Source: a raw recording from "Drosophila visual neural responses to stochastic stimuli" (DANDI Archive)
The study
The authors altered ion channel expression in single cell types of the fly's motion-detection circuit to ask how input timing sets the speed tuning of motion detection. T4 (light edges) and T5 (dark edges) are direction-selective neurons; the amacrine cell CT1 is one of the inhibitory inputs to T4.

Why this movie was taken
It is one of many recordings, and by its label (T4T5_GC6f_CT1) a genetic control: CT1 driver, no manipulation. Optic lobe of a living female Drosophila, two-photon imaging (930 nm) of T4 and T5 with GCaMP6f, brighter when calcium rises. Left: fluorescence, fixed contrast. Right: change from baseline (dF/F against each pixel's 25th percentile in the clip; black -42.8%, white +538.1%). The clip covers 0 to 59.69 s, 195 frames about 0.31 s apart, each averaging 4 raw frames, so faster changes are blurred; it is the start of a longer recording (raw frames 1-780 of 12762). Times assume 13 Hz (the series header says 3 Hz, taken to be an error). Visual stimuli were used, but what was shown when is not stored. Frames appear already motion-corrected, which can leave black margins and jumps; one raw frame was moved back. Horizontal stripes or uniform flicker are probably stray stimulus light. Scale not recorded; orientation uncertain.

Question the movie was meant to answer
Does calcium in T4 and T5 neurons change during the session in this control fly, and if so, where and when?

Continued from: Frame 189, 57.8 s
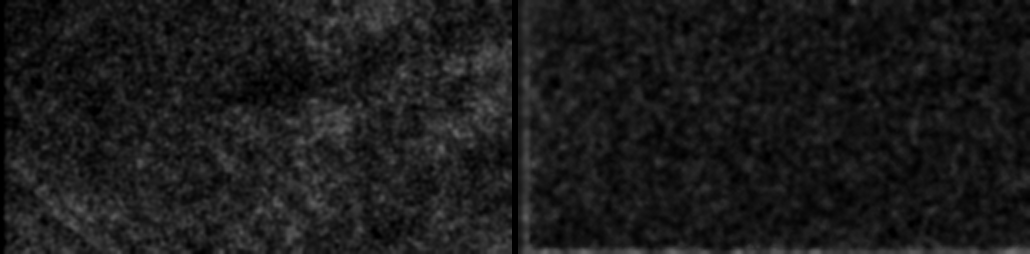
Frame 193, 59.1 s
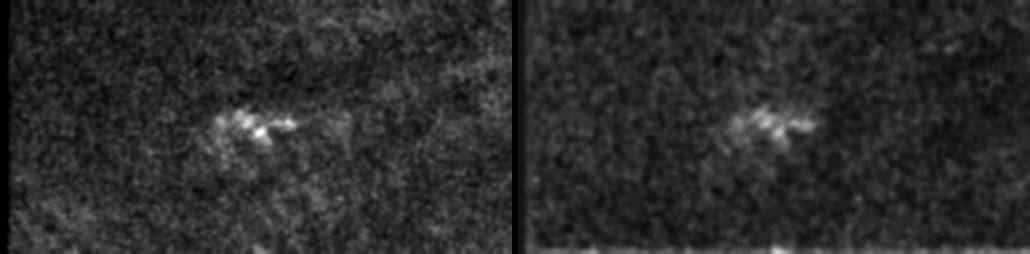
T4 and/or T5 neurons respond again after about 11 s without a clear wave. A branched group of processes near the centre, within the row that led the third wave, is at rest through 58.5 s, apart from one faint spot at its tip. The group rises together at 58.8 s and strengthens by 59.1 s in both fluorescence and change from baseline. Its separate lobes, probably neighbouring terminals or dendritic branches, keep their arrangement as they brighten, the middle ones most. This fits calcium building over several tenths of a second during preferred-direction drive. The brain shifts slightly, but the adjoining indicator-rich patch and the diagonal bands do not brighten comparably, so focus or stray light is an unlikely main cause.

The group may be the start of a fifth wave, although no handover to neighbours is visible yet. The even background now rises clearly, gaps included, so the display is probably brightening. As in the first and third waves, the response comes during the brightening, which suits a bright edge driving T4, though this remains a guess.

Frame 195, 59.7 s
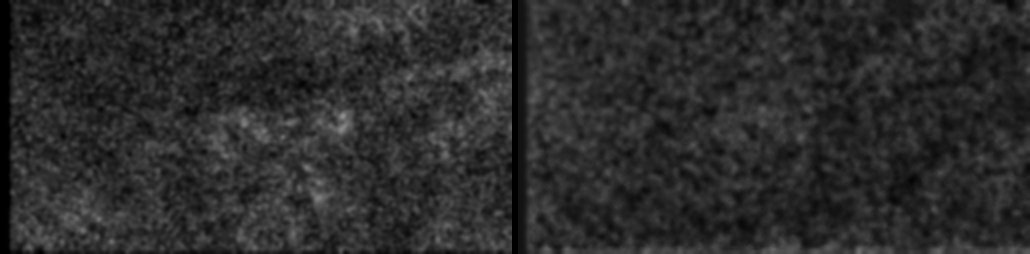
The T4 and/or T5 neurons end this response within about 0.6 s, and no neighbouring group takes over. By 59.4 s the outlying prong of the branched group has dropped almost to baseline, while the middle lobes and faint strands beside them remain weakly raised; by 59.7 s the change from baseline is nearly even. The lobes are still faintly visible in place in fluorescence, so a focus shift is unlikely to explain most of the loss. Preferred-direction drive has probably stopped, with calcium being cleared and GCaMP6f releasing it. The adjoining patch looks brighter in fluorescence but not in change from baseline, so it is probably resting, indicator-rich neurites.

The suggested fifth wave is therefore only a local response so far. Its next columns may lie outside this plane, or an edge may be moving in a direction that few cells in this plane prefer.

Across the clip, calcium in this control fly does change, in brief, local, often travelling responses between long rests. The waves come in two opposite directions, each once as the background rises and once as it falls, so bright and dark edges driving T4 and T5 are likely, but neither the stimulus nor the cell type is recorded.

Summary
T4 and T5 neurons compare offset, differently timed inputs, so in other work they respond mainly to motion in their preferred direction. Depolarization admits calcium and GCaMP6f brightens, then fades as calcium is cleared. Here the labelled processes are mostly near rest (0 to 11 s, and long stretches later). Their activity comes in brief episodes that pass between neighbouring groups, as expected if motion recruits successive retinotopic columns. Waves run at 11.4–14.2 s, 24.0–26.2 s, 32.9–35.7 s (the strongest, peaking around 33.5–34.5 s) and 45.2–47.7 s. The first two cross the field one way, the last two the opposite way. A weaker group responds around 17–20 s, and one local group at 58.8–59.4 s. Individual groups usually fade within about a second. Slow, nearly even changes of the background add as much to the unlabelled gaps as to the neurites, so they are probably display light rather than calcium. The first and third waves run as it rises, the second and fourth as it falls. Brain movement accompanies every wave and distorts parts of the third and fourth most.

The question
Yes, calcium changes, but the movie answers the question only partly. Where and when are clear within this plane: groups from one end of the field to the other respond in order at the times above. The frame at 33.5 s is the best evidence, with the central cluster high in both fluorescence and change from baseline while much of the field rests. The frames at 0.0 and 59.7 s show near rest, while those at 20.9 and 43.1 s show a raised, even background without a local response. Resting fluorescence falls slowly, by about 12% between the first and last dark rests, in dim and bright tissue alike, so bleaching or focus is likelier than a calcium drift. Other control flies respond at similar times (about 12–13, 25, 34–35 and 46–47 s), so these waves are probably evoked by a shared stimulus. The movie cannot prove T4 or T5, separate dendrites from terminals, or speak for the rest of the session.

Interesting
The waves pair by direction. The first and second share much of one route and the third and fourth partly share another, yet each pair contains one wave during brightening and one during dimming. Bright and dark edges moving each way would do this, since T4 and T5 of the same preferred direction end in the same lobula plate layer (PMC5582866). The first pair comes late in its background ramps and the second pair early, as if the edges entered from opposite sides. Moderate confidence. Stimulus logs and T4- or T5-specific drivers would test it.

The third wave advances unevenly: it slows to about half its speed around 33.8–34.5 s, then recovers. The other waves are also irregular, so the plane may cut the retinotopic map unevenly; a change in motion speed is the alternative. Low confidence, because the brain moved. Constant-speed edges with volumetric imaging and receptive-field mapping would test it.

The brain moves during each of the four waves and much less during the rests measured. The fly may be turning or walking in response to the same motion. Locomotion and octopamine alter the gain of lobula plate motion neurons in other work (PMC4443275), but they need not explain the third wave's strength, since that wave is also the most extensive in two of three other control flies. Low confidence. Leg tracking, a calcium-insensitive reference label and repeated identical edges would test it.

